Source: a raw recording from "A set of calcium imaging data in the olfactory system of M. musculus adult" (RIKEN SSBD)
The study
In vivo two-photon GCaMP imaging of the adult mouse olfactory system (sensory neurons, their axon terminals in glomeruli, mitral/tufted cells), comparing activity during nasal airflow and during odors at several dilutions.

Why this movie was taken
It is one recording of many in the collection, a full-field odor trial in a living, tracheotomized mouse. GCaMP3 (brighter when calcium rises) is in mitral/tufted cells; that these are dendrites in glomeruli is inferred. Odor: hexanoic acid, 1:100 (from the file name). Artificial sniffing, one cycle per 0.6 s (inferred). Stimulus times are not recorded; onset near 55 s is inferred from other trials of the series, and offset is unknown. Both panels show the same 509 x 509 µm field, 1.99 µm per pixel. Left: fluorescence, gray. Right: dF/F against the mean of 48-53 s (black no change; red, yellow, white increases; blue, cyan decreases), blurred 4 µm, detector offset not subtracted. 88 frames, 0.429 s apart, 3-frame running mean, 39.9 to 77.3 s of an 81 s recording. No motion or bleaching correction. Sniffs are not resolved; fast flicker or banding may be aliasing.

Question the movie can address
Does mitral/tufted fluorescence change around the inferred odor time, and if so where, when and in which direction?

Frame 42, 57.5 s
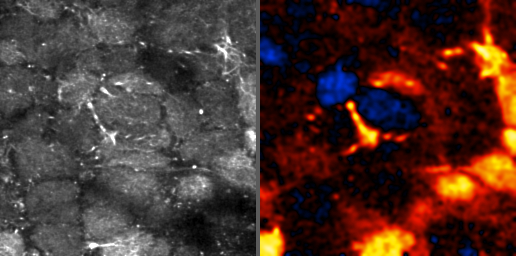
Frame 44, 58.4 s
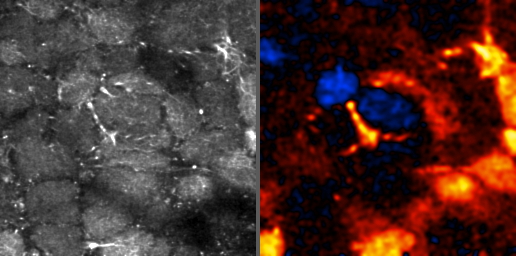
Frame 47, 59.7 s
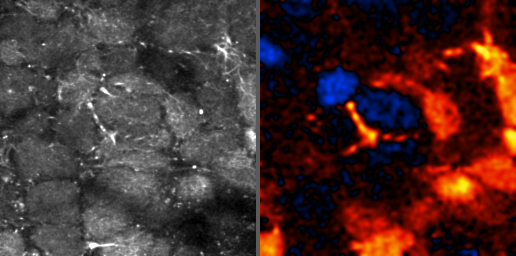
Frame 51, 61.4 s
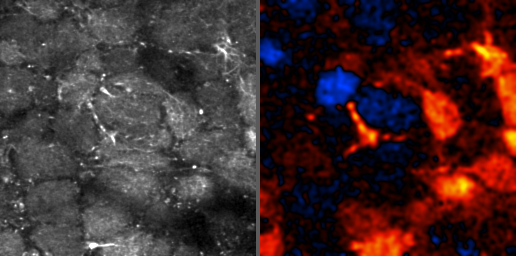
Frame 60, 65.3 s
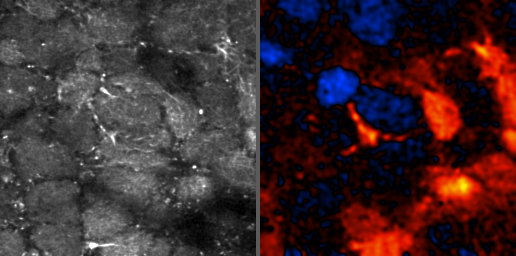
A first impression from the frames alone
Late-on, late-off glomerulus that is strongest after the other responders have collapsed. Seen: this tuft leaves baseline about 2.5 s after the others and holds while they ease. It does not fall with them at 67.4-68.3 s. In the close-up it looks brightest near 69.6 s, more than a second after most excitation has gone, then tapers until about 75-76 s. The notes describe a plateau, but the sheet suggests a small increase after offset. A delay in odor delivery or slow sensory input could shift both edges, but a peak after offset also needs release from lateral inhibition, a tuft network that sustains itself, or slow facilitating glutamate release (known for hexanoic acid in other mice, per the notes). The same tuft is late in two repeats, so this is a stable property of the glomerulus.

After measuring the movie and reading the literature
One glomerulus lags odor at both ends
In three of three trials of the same field of one mouse's olfactory bulb, one cluster of dendrites brightened about 3 seconds after its neighbors responded to hexanoic acid and faded about 4 seconds after them; it did not brighten when the odor stopped, and it kept a ripple that matches the sniffing rhythm while it faded.

Most responding dendritic tufts in this field follow the odor closely: they light near 55.5 s, adapt by about a third between 60 and 67 s, and collapse near 67.7 s. One tuft, about 79 µm across, does not. In 3 of 3 trials its half-rise comes 2.8-3.0 s, and its half-fall 4.0-4.1 s, after the fast responders. It is sharply bordered, late across its area and unsaturated; drift is at most a quarter pixel. The 3-frame average spans only 1.3 s and acts on all tufts alike, so it cannot make this difference. The late-on, late-off tuft is real in this field.

The rest of the finding fails. In 0 of 3 trials does the tuft brighten after offset: dF/F at 68.6-70.1 s is slightly below the plateau, and only 9-15% of pixels increase. The same comparison detects true rises elsewhere. The apparent peak is probably contrast, as surrounding excitation vanishes (inference). By the first reader's own criterion, disinhibition is not needed.

What sustains the tail? Decisive tests (sensory terminals, airflow stopped at offset, odor duration) could not be run, so cause is untested. One clue is in the movie. A 0.6 s sniff sampled every 0.429 s should alias to a 1.5 s ripple. In this tuft it is 0.003-0.005 before odor, 0.027-0.030 late in odor and 0.023-0.032 after offset, 3 of 3 trials; none of 115 overlapping control ROIs reaches 0.02 after offset in all three. Fast tufts ripple during odor and then lose it, and a tuft that brightens after offset has none, so light alone is not the cause. Ripple phase is continuous too, but so it is in 9 of 115 controls, so I give it no weight. The tail therefore looks paced by breathing, which favors lingering sensory drive over a tonic self-sustaining state; a bulb circuit gated by inhalation remains possible. The ripple's unchanged depth while the mean falls by half is not uniquely predicted by either.

A slow filter of about 6.5 s plus a steep saturating curve fits the mean trace, without saying where the filter lies. One slow odor concentration shared by all glomeruli cannot delay both edges of one tuft.

The kind of response is known. PMC4219419 describes mitral cells with delayed, slow-rise and slow-decay responses to 15 s odors; PMC8059884 shows slow glutamate rises with hexanoic acid. What may be new is the two-edged lag of a whole tuft with a sniff-rate ripple outlasting the fast tufts'. The dataset record has no paper text, and the probable source paper is unchecked.

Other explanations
1. Slow recruitment in the bulb, gated by each sniff (mitral-type slow rise and decay, external tufted cells, glutamate build-up): about 32%. For: mitral slow rise and decay (PMC4219419); slow glutamate rises with hexanoic acid (PMC8059884). Against: no direct evidence here. A purely tonic self-sustaining state does not predict the ripple after offset.
2. Lateral inhibition delaying onset, with release sustaining the tail: about 8%. For: fast responders adapt while the tuft rises; inhibited tufts lie nearby. Against: no increase when other responders collapse, 0 of 3 trials. It could still contribute to late onset.
3. One shared slow odor concentration with different thresholds: under 3%. A high threshold gives late on but early off, a low one the reverse; neither gives both.
4. Motion, focus, bleaching, saturation, display, excerpting or the 3-frame average: under 2%. The average spans 1.3 s and acts equally on all tufts; lags of 3-4 s between tufts in the same frames exceed it. It attenuates the ripple (computed factor about 0.2) rather than creating it; that the ripple is an alias is assumed.
5. Slow GCaMP3 decay: under 2%. Six fast tufts fall from 90% to 10% within about 1.3-3.9 s, while the late tuft takes about 5 s and starts later.

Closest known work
Nearest: PMC4219419 (opened in passages): two-photon calcium imaging, 15 s odors; mitral but not tufted cells show delayed onset (0.5-2 s or later) and 'slow rise and slow decay', some rising throughout; occasional off responses. Same: seconds-late onset and slow decay in bulb output during long odors. Differs: single somata, not a whole tuft; no post-odor sniff-rate ripple in the passages read.
PMC8059884 (opened in passages): glutamate imaging on mitral/tufted dendrites; slow facilitating rises with hexanoic acid as the example, prolonged increases returning slowly to baseline, glutamate and calcium dynamics highly correlated. Same: glomerular scale, odorant, glomerulus-specific slow dynamics. Differs: 2-4 s odors; no paired 3 s on-lag and 4 s off-lag in the passages read.
PMC3578271 (opened): true OFF responses in juxtaglomerular neurons, separated from long-delay ON responses by varying odor duration. The tuft here has no OFF rise.
PMC6397951 (opened): glomerulus-specific onset latency, over about 150 ms.
PMC3610170 (opened): mitral/tufted dynamics relatively simple under anesthesia; offset responses tied to sniff bursts.
PMC9352350 (opened): no match for the search words.
Left as possibly new: one whole tuft with both edges lagging in the same trials, and its sniff-rate ripple outlasting that of the fast tufts.

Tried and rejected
Post-offset peak by raw, ring-subtracted, per-pixel, tuft/ring ratio and right-panel brightness: ratio and brightness show no consistent excess in any trial, and the averages are lower. Single frames vary: in Hexanoic_2 panel brightness dips at 69.1 s and recovers at 69.5 s, still below 67 s. Left and right halves of the tuft both fall after offset. Simple low-pass, two low-pass and delay models fit worse. First ripple analysis with cubic detrending was noisy where the baseline was recovering; repeated with a local-mean filter and controls. Pooling fast tufts mixed ripple phases and understated their ripple, so each was measured separately. Phase continuity was dropped as evidence because controls also show it. One picture failed to draw at the end of a check after its numbers were printed. All 10 literature searches were used.

